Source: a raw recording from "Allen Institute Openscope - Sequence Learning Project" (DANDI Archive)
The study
Head-fixed mice on a running wheel passively watch three 2 s greyscale natural movie clips (A, B, C) while multi-plane two-photon imaging covers four visual cortical areas at two depths each. Sessions with clips and grey screen in random order come before and after training on the fixed sequence A-B-C.

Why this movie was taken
It is one of many recordings, not chosen for its content, from a random-order session with no earlier A-B-C training on record. Awake female mouse 686385, 157 days old, Cux2-CreERT2;Camk2a-tTA;Ai93; lateromedial visual cortex (LM), 175 µm deep, 66 min into the session. GCaMP6f in upper-layer excitatory neurons brightens when a cell fires. Left: fluorescence, fixed contrast. Right: same field as dF/F against each pixel's median in this clip, black 0% to white +45%; flickering speckle is noise. Pixel 1.17 µm; 142 frames over 0-59.25 s, about 0.42 s apart, each averaging 4 raw frames, so brief events are blurred. Single plane, motion-corrected by the authors, smoothed. Stimuli change about every 2 s: C is on at 0 s, A starts at 0.8 s; grey starts at 2.8, 16.8, 20.8, 24.8, 40.8, 54.9 and 56.9 s. Running speed reads 0 throughout.

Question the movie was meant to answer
Which cells, if any, change in fluorescence, when, and does this relate to the clips or grey screen before sequence training?

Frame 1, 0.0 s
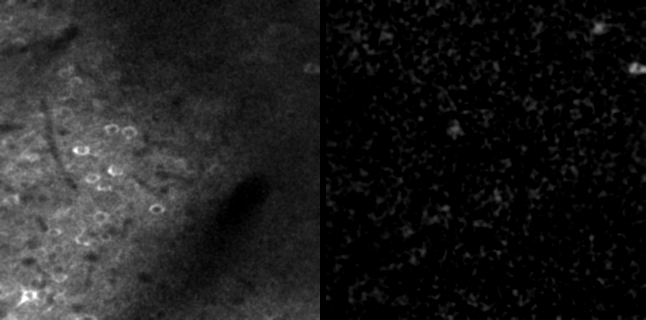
Excitatory neurons of upper layer 2/3 in LM, a higher visual area, sit here in a mesh of dendrites and axons crossed by blood vessels. Many somata appear as rings because GCaMP6f fills the cytoplasm and is largely kept out of the nucleus. The diffuse glow between them is neuropil, while vessels are dark because blood lacks the indicator and absorbs light. A large vessel, probably with others nearer the surface, likely shades the dimmer half of the field, so faint cells there are not necessarily silent.

Visual input reaches these cells largely through V1, with thalamic and feedback input as well. When a cell spikes, calcium enters through voltage-gated channels and GCaMP6f brightens, then fades over hundreds of milliseconds. In mouse cortex, layer 2/3 firing is typically sparse. The experiment asks which cells follow the clips or grey before any A-B-C order is learned.

With clip C on and the mouse still, the population is mostly quiet. The clearest rise is in a dim soma at the field's edge; a second dim cell nearby and one ringed soma in the brighter tissue are more weakly raised. The brightest somata show no matching rise, so their brightness probably reflects expression or resting calcium. One frame cannot link these cells to C.

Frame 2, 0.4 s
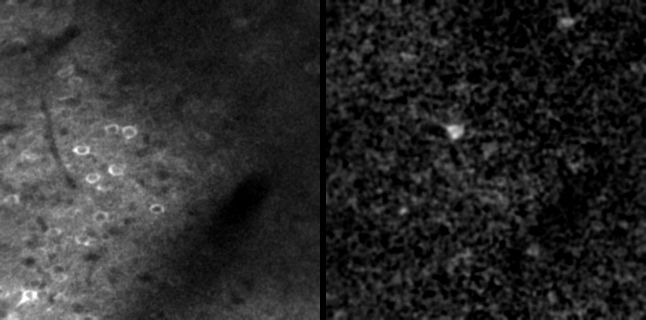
One ringed soma, the member of a close pair nearer the large vessel, is now probably firing a further burst. Its weak rise at 0 s has grown into the strongest signal in the field, so calcium is still entering faster than it is cleared. Its immediate ringed neighbour does not follow, which suggests activity particular to this cell rather than a shared local drive.

The two dim cells raised at 0 s have meanwhile faded close to background. That suits the fast decay of GCaMP6f after a brief event, though a slight focus shift could also dim such faint somata. Another dim soma nearby is now weakly raised.

The neuropil is slightly higher across much of the field, perhaps from summed axonal and dendritic activity, but a small focus or brightness change is equally possible. Clip C is still on and the mouse is still, so this cell's rise falls late in C; only repeats could show whether the clip drives it.

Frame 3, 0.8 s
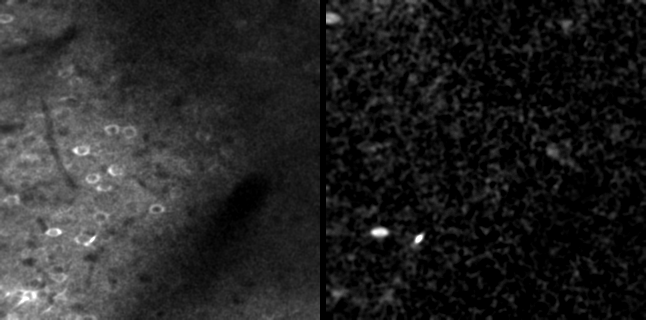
A new, separate set of neurons is now active, while the ringed cell of the close pair has probably stopped its burst: its signal has fallen to near background within one frame, so its calcium is being cleared without much further spiking. Two sites in the brighter tissue that were at or near background have jumped above the display range, as has a ringed soma at the field's corner, more weakly. One is a whole soma. The other is a narrow patch along one side of a ringed soma whose remainder barely rises, so it may be an overlapping neighbour clipped by the plane or a dendrite rather than that cell.

Neuropil falls slightly while these cells rise, so shared brightening does not explain them. Clip A begins at about this frame, so they could be responding to its onset, but averaging leaves late C or spontaneous firing possible.

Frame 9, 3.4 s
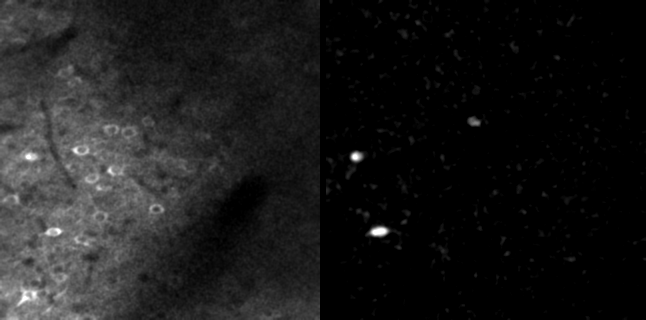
Firing passed between small groups of neurons across clip A, died down, then resumed with a partly different group after grey began. The whole soma active at A's onset stayed high at 1.3 s, while the narrow patch and corner cell faded. The irregular, always-bright cell at the field's edge then flared, as did a dim soma beside the large vessel, which peaked at 1.7 s; shading had not hidden its activity. By 2.5 s almost all was quiet. The irregular cell kept its resting brightness after the transient, so that brightness doesn't report ongoing firing.

At 3.4 s, about 0.6 s into grey, the A-onset soma fires again, with a compact, filled-looking soma and, more weakly, a small ringed one. Firing in both conditions argues against strict selectivity for A; responses to stimulus changes or spontaneous bursts both fit. The neuropil has dimmed, perhaps as shared input declines, but this began before grey, so loss of the clip cannot be the whole cause, and a slight focus or brightness drift remains possible.

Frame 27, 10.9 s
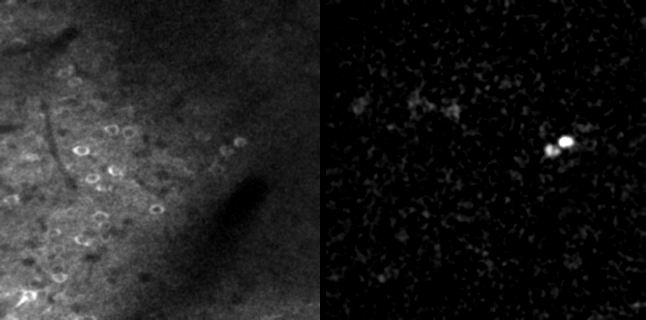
Firing stays sparse as grey gives way to clips A, B and then A twice, with different neurons briefly active. The cells firing in grey are back near background by 4.6 s, just before grey ends, so they gave a short burst rather than sustained grey activity. At 5.9 s, about 1 s into A, one soma near the end of the thin vessel fires strongly; it is near background again by 6.3 s. At 7.6 s, 0.8 s into B, a different, tapered soma near the irregular cell fires just as strongly and is quiet by 8.0 s. Only weak, patchy signals follow in the next A.

Now two neighbouring ringed somata in the shaded tissue near the large vessel are active together, one more strongly. They may share input or be connected, but one coincidence cannot tell. The frame falls almost at the change from one A to the next, and a rise this large probably began late in the first.

The neuropil, about 4% below its median at the end of grey, recovers as A starts, which fits renewed visual input. It sags again to about 3% below at 10.1 s, during A, so dimming isn't confined to grey.

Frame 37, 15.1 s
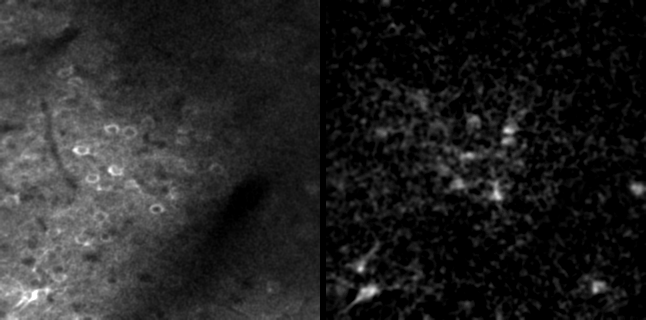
The stronger of the two shaded neighbours fires again, now early in C, and many sites then rise together early in the next A. Its first burst is fading at 11.3 s and over by 12.2 s. It starts to rise again around the change to C and is strong at 13.0 and 13.4 s, 0.2–0.6 s after C begins, while its old partner barely follows. Instead a dim soma about 80 µm away fires with it, and a short process at the field's edge also lights up; all have faded by 14.3 s. C may drive both somata, though one presentation cannot show it. At 14.7 s, late in C, one ring of the close pair fires moderately.

At 15.1 s, 0.3 s into A, several somata and processes rise together, including one beside the irregular cell. The ring that fired at 14.7 s dims as its own transient ends, while other bright rings and the vessels keep their place and strength. Joint firing therefore fits better than brain movement through the focal plane, though a very small shift can't be excluded.

The neuropil also dims around 11.8–12.2 s during A, weakening the earlier link between dim neuropil and grey.

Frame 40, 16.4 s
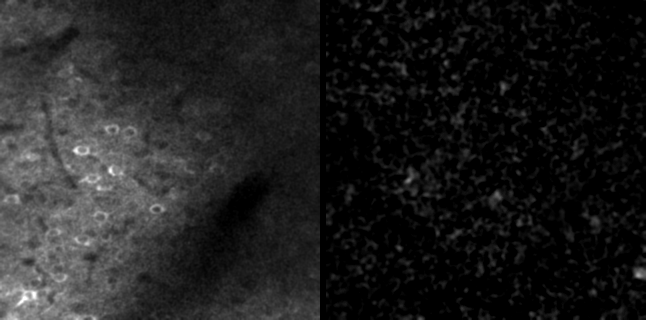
The joint burst early in A dies away by 16.0 s, while one small cell or thick dendrite near a bright ringed soma keeps brightening, so it is probably still firing. At 15.5 s activity has partly passed to new sites: a dim ringed soma beyond the close pair rises, and the patch beside the irregular cell grows. By 16.0 s nearly all have gone. The bright rings hold their strength from 15.1 to 16.4 s, so the fading looks like calcium clearance after short bursts rather than tissue leaving and re-entering the plane.

The teardrop-shaped site instead grows from 15.1 s to its strongest at 16.0 s, about 1.2 s into the clip, when its surroundings are quiet. Its tapered end may be a dendrite. It is nearly at background by 16.4 s, which fits clearance after a burst lasting under a second or so.

A dim soma at the field's edge is now weakly raised. The neuropil, about 2% above its median at 15.1 s, has already eased to that median before grey arrives, so losing the clip did not cause this fall.

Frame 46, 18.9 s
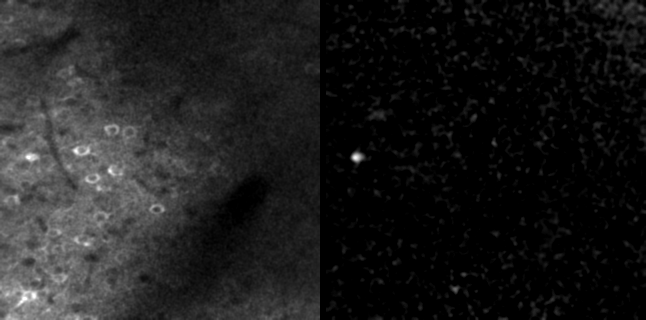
Layer 2/3 quiets through the grey screen, then one soma fires strongly just as clip A begins. Early in grey, a few dim cells in the shaded tissue rise weakly. The clearest, beyond the large vessel, stands out only at 17.2 s, about 0.4 s into grey, and is gone by 17.6 s, which suits a brief burst, though a small fluctuation looks larger as dF/F in such dim tissue.

Neuropil falls in steps to its lowest at 18.1 s, with almost no soma active. Loss of clip-driven input probably contributes, as in the first grey period, but neuropil also dimmed during clips and begins recovering by 18.5 s, before this clip, so slow brain-state changes or focus drift remain possible.

At 18.9 s the compact soma that fired in grey at 3.4 s jumps from background within one frame while its neighbours keep their shapes and brightness, so this looks like real spiking rather than movement. A fast onset response to A fits, but averaging also allows firing in the last moments of grey, and its earlier burst in grey argues against a strict tie to A.

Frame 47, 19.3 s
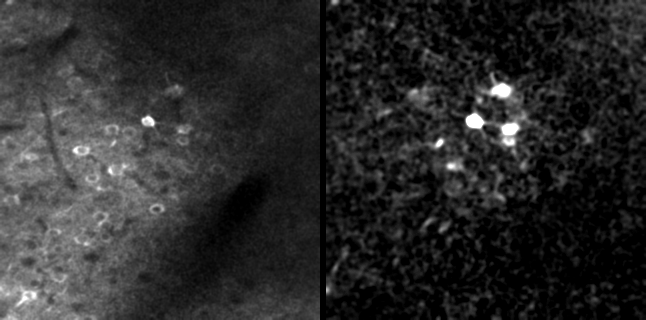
A tight group of layer 2/3 neurons fires together about 0.5 s into clip A. Three neighbouring somata go from near background to above the display range within one frame, and a ringed cell beside one of them rises more weakly, as do several small sites. Fine processes, probably dendrites, show at some of these somata, as expected if spikes spread back and raise calcium there. Two of the three had risen more weakly at 15.1 s, also early in A, which hints at drive by this clip, but they stayed quiet in the earlier A presentations.

A depth shift bringing these cells into view is unlikely to be the main cause. The vessels and most bright rings keep their place and lie within about 15% of their usual strength; only the fainter ring of the close pair is clearly weaker. Neuropil brightens by about 6% in the same frame, which fits many axons and dendrites being active at once, although a brightness change could add to it.

The soma that fired at 18.9 s is already near background, which fits a brief burst.

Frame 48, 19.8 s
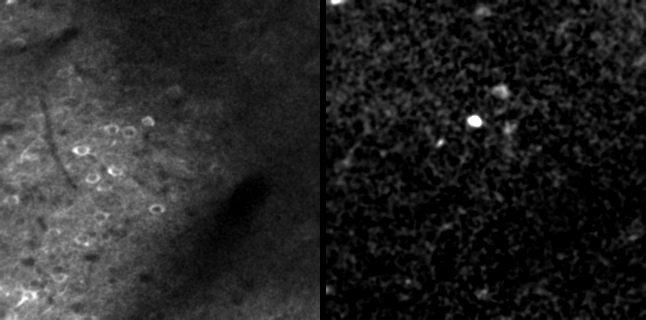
One soma of the tight group is still strongly active about 1 s into A while the others stop. It still exceeds the dF/F display range, but its fluorescence has dropped and its ringed outline shows, so its calcium is probably already falling after a larger or longer burst than its neighbours'.

The other two somata have dropped to weaker signals and the ringed cell beside one is nearly at background, while the fine processes have vanished. The bright rings outside the group have hardly changed, so this fading is better explained by calcium clearance after short bursts than by the tissue moving out of view. Dendrites clear calcium quickly because they hold little cytoplasm, which could be why the processes go first. A small elongated site nearby, probably a dendrite or small cell, keeps a weaker signal.

A cell cut by the field's corner, already weakly raised at 19.3 s, now brightens further and is probably firing, although only part of it is in view. Neuropil has fallen from its surge but stays above its median, so the population event is fading rather than over.

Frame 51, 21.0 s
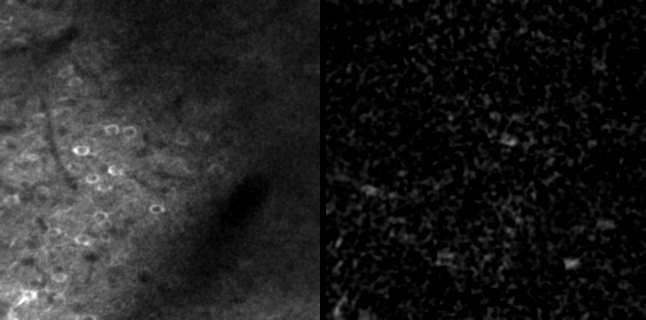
Firing passes from cell to cell late in A, then the layer falls nearly silent as grey begins. The soma still strong at 19.8 s has roughly halved its signal by 20.2 s and then fades out, as calcium clearance after a burst would produce. A soma nearer the large vessel now flares about 1.4 s into the clip, alongside a tiny bright site that may be a dendrite or cell fragment. The bright rings hold their strength, so both are probably active rather than carried into view.

Both signals are gone at 20.6 s, when the close pair's ring nearer the large vessel rises moderately, probably from a small burst. This is the cell that fired late in C at 0.4 s, and it now fires late in A, so it isn't tied to one clip. Its rise precedes grey, so grey did not trigger it.

At 21.0 s, about 0.2 s into grey, only weak patches remain. Neuropil had already dropped to about its median at 20.6 s, before grey, so grey alone cannot explain the quieting.

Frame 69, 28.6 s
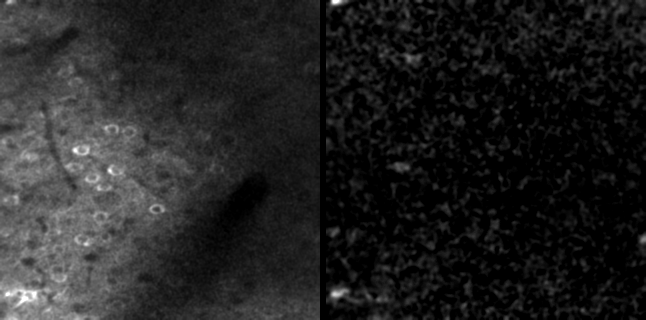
Two shaded somata fire early in both C clips here, as they did at 13.0 s, so clip C probably drives them, while grey proves far from silent. At 21.4 s, 0.6 s into grey, a soma in the brighter tissue fires strongly. From 23.1 s, 0.3 s into C, the soma near the large vessel and the one about 80 µm away fire together, then fade by 24.4 s. The nearer one fires again alone at 25.2 s, 0.4 s into grey, with the dim soma beside the vessel that was active at 1.7 s; another soma follows at 25.6 s. At 27.3 s, 0.5 s into the next C, the pair fires together with its strengths reversed.

The pair has now answered all three C onsets seen. The farther soma has stayed quiet in every A, B and grey period, whereas the nearer one also fired at an A change and in grey, so it is less selective. The ringed landmarks hold steady, which favours spiking.

Neuropil is lowest at 26.1 s, in grey, as weaker visual drive would predict. By 28.6 s the pair is quiet, and a corner cell and a site beside the irregular cell are raised.

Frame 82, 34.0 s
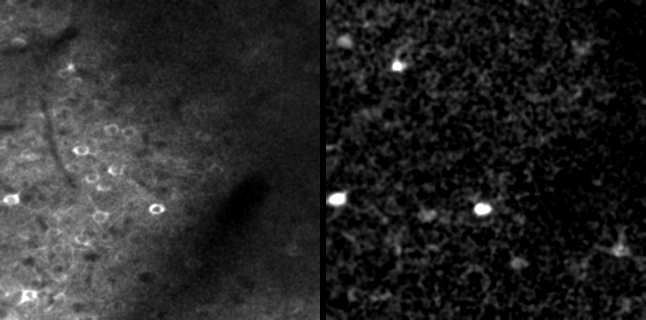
The C pair fires again, more weakly, in the second of two successive Cs, and sparse firing then passes through other neurons across two A clips. At 29.0–29.4 s, 0.2–0.6 s into C, both shaded somata rise to roughly half or less of their strongest signal, which could be adaptation to the repeat or ordinary variability. At 30.7 s, late in C, one bright ring fires strongly with several weaker cells. At 31.9 s, in A, a cell at the field's edge lights up with a long, branching process, probably a dendrite carrying calcium from back-spreading spikes. A soma beside the thin vessel is raised at 31.1–32.4 s and quiet by 33.2 s, when other cells, including two from the group at 19.3 s, rise weakly early in the next A.

The ringed soma beside the large vessel fires from 33.6 s and stays strong at 34.0 s, about 1.2 s into A, joined by an edge soma and a compact site. Bright landmarks hold their strength, so all three are probably spiking.

Neuropil falls to about 2% below its median at 31.9 s, within A, then climbs steadily as activity builds.

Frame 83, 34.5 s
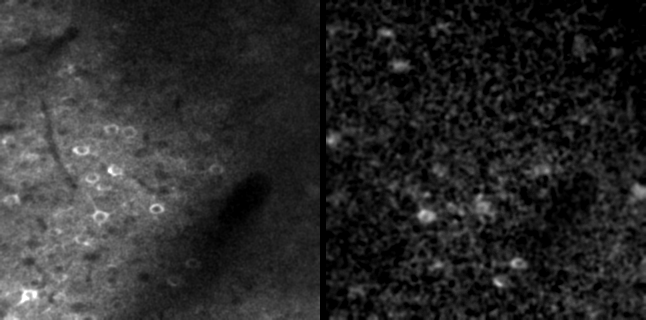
The three strong flares end together late in A, about 1.6 s in, as their calcium is cleared. The ringed soma beside the large vessel keeps its shape and a residual glow, its ring still about 1.4 times its usual strength. The edge soma drops from above the display range to near background in one frame, and the compact site keeps only a weak signal. The close pair's rings hardly change between the two frames, so there is no sign that the tissue moved; short bursts of different sizes can account for the different speeds of loss.

Smaller signals now spread over other cells. A ringed soma in the brighter tissue and two neighbouring somata in the shaded tissue by the large vessel are moderately raised. One of these two is the dim soma that fired at 1.7 s and again at 25.2 s, so it is active in A and in grey. The first soma and the other of the two were already faintly raised at 34.0 s, which suits small bursts.

Neuropil reaches nearly 5% above its median, one of its highest values, so many axons and dendrites may be active even as the strongest somata stop, though a brightness change could also contribute.

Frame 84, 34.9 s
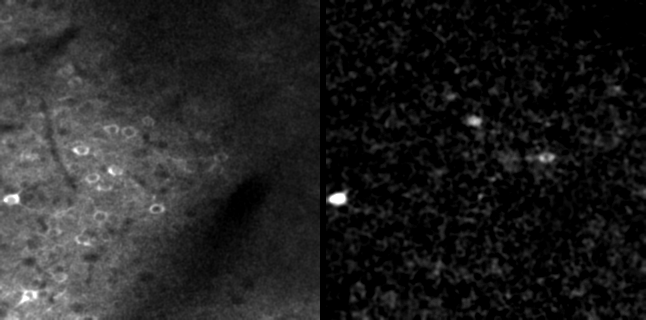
The edge soma that flared at 34.0 s has very probably just fired a second strong burst. It was a dim ring near background at 34.5 s and now exceeds the dF/F display range at the same site, with a short stub that may be the base of a dendrite. Two bursts within about a second, with calcium cleared between them, suggest intermittent rather than sustained drive. The bright rings stay steady, so refocusing is unlikely to explain so large a jump. Clip B is only about 0.1 s old, so given cortical delay and GCaMP6f's rise time, firing may have begun late in A.

The three somata raised at 34.5 s are back at or near background, as expected when calcium clears after small bursts. A soma beside the close pair, one of the group that fired at 19.3 s, is moderately raised, as is one in the shaded tissue; both are probably small bursts at about the same clip change.

Neuropil drops from its high to about 1% above its median with no grey screen, again separating its falls from grey.

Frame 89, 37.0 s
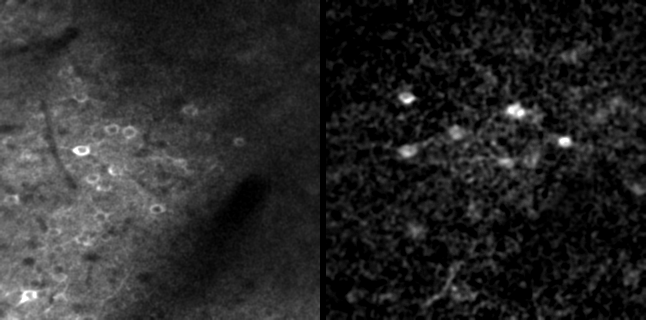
Strong firing passes from one neuron to another during B, the layer falls almost silent, and several cells rise together as C starts. The edge soma is near background by 35.3 s, when a cell beside the irregular one flares together with a short process, and a soma beyond the thin vessel fires too. The first cell's stepwise fading through 36.1 s suits calcium clearance after a burst.

At 35.7 s, about 0.9 s into the clip, one ring of the close pair fires strongly. A long process, probably a dendrite, lights up with it, as expected if spikes spread back and open calcium channels there. Its partner barely rises and other rings hold steady, so this is cell-specific spiking. It keeps a moderate signal at 36.1 s and is quiet at 36.6 s.

Near silence at 36.6 s, late in B, again shows that grey isn't needed for quiet. At 37.0 s, about 0.2 s into C, neuropil recovers and scattered somata rise. Among them is the C pair's nearer soma, strongly, with the farther one just starting, as in earlier Cs. The brightest ring and one of the close pair also rise while keeping their shapes, so this is probably firing rather than a depth shift.

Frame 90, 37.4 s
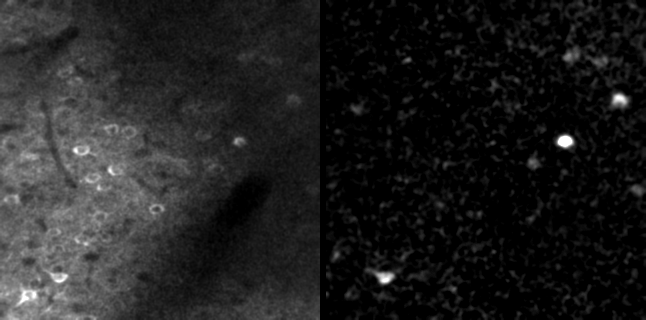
Activity narrows from scattered somata to a few cells about 0.6 s into C, led by the pair that has answered every C onset seen. The soma near the large vessel, already raised at 37.0 s, shows as a strong, more filled spot in raw fluorescence, so calcium is probably still entering faster than it is cleared. The farther soma, only weakly raised then, now fires strongly too, so within this presentation the two share a clip but not exact timing. Common visual drive with different delays could do this, as could a connection.

A tapered cell near the irregular one also rises from background. It is the cell that fired at 7.6 s, in B, and not the one that flared at 35.3 s, so it isn't tied to C. The irregular cell itself does not follow, which suggests cell-specific firing.

The bright ring that rose at 37.0 s is back at background with its outline intact, and the other scattered cells are quiet, which suits finished small bursts; the close pair's rings keep their normal strength. Neuropil falls sharply during the clip, again without grey.

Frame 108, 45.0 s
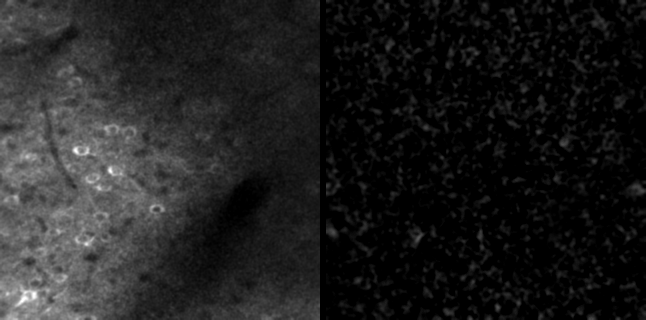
The C pair fires again in the next C, after its nearer soma has fired alone in grey, so the two differ in selectivity. Both are near background by 38.7 s. At 39.9 s, about 1.1 s into B, a ringed soma between the large vessel and the close pair fires. At 41.2 s, about 0.4 s into grey, the pair's nearer soma is strong at the same site as at 37.4 s while the farther stays quiet. Most rings hold steady, so this is spiking. As at 25.2 s, it falls shortly after a clip gives way to grey, so a response to that change fits, but not every grey evokes it.

Later in grey, only a cell beside the thin vessel and a tiny site, perhaps a dendrite, stand out. At 43.3 s, 0.5 s into C, both pair somata fire, the farther more strongly, with another soma in the brighter tissue. They are fading at 43.7 s. The tapered cell of 37.4 s rises weakly then.

Neuropil is lowest at 42.0–42.4 s, in grey, and recovers with C, as visual drive would predict. By 45.0 s, about 0.2 s into another C, the pair is only faintly raised.

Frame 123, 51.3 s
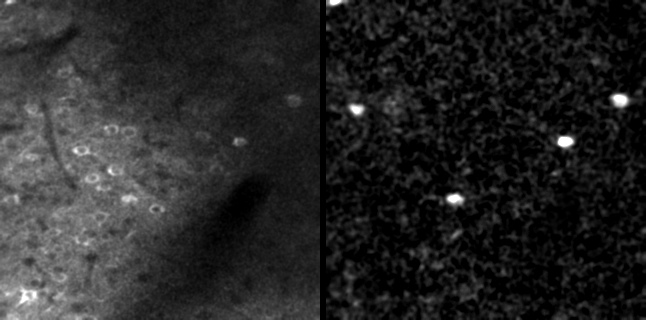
The C pair fires in both C clips here, at 45.4 s and now at 51.3 s, each about 0.5 s after onset, and stays quiet in the A and B between. That makes eight C onsets out of eight, which is strong evidence that the clip drives these two cells. At 45.4 s a ringed soma beside the large vessel fires with them, but it fires again at 47.1 s, early in A, with a thin process, probably a dendrite carrying calcium from back-spreading spikes, and at 48.7 s, late in A. It is therefore active in more than one clip. At 46.2 s, late in C, only the compact soma beyond the thin vessel is weakly raised and neuropil is very low, without grey.

A soma in the brighter tissue is raised at 49.2 s and stronger at 51.3 s, both about 0.4–0.5 s after a clip begins, but the first clip is B and the second C. That could be a general onset response, or chance from two events.

At 51.3 s a soma beyond the thin vessel and a corner cell also surge. The bright rings hold steady, so spiking is the better explanation for all five.

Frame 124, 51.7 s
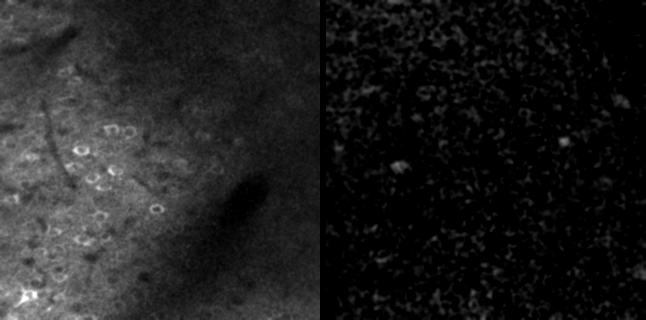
The joint burst of firing ends within one frame, about 0.8 s into C, and the layer goes nearly quiet while the clip is still on. The C pair keeps a weak glow at its own sites, the nearer soma more clearly, which fits calcium being pumped out after a short burst. Because the pair stops long before C does, it probably follows C's opening images or its onset, not the whole clip.

The soma in the brighter tissue, the cell beyond the thin vessel and the corner cell drop to background with almost no residue. For signals that exceeded the display range this is fast, even for GCaMP6f, so their spiking probably ended early in the averaging window of the previous frame. The bright rings keep about the same strength across both frames, which gives no sign that the focal plane moved.

A soma near the end of the thin vessel rises weakly and appears in raw fluorescence, probably from a small burst. Neuropil falls widely without grey, so this drop can't be blamed on losing the clip.

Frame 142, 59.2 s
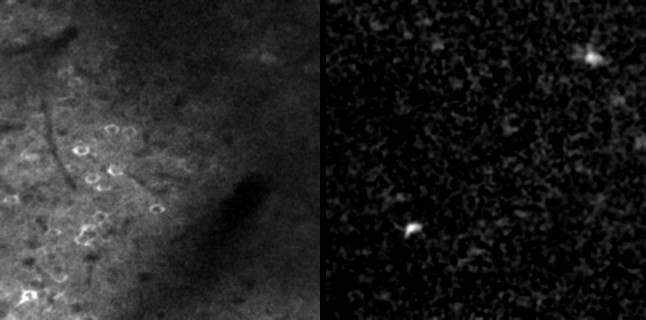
Strong firing continues from C through A and four seconds of grey, and the C pair's farther soma starts to rise as C returns. At 52.5 s, late in C, the brightest ring near the thin vessel fires with branching dendrites lit beside it; it stays strong at 52.9 s as A begins, so A did not start the burst. At 53.8 s, 1 s into A, a cell next to that ring lights up with processes radiating from it, while a soma beyond the thin vessel fires too.

About 0.6 s into grey, an edge soma fires and a ringed soma with fine processes rises more moderately. At 56.3–56.7 s, still in the first grey, a ringed soma near the thin vessel's end fires strongly while the bright ring beside it doesn't. At 58.0 s, in the second grey, a shaded soma fires, and the compact soma active in grey at 3.4 s follows. Such firing is either spontaneous or an after-effect of clips.

At 59.2 s, about 0.3 s into C, the farther C soma is faintly raised, and a distant shaded soma and a tapered site are stronger. Neuropil is high in early grey but falls to its lowest of this stretch at 57.1 s, late in that grey.

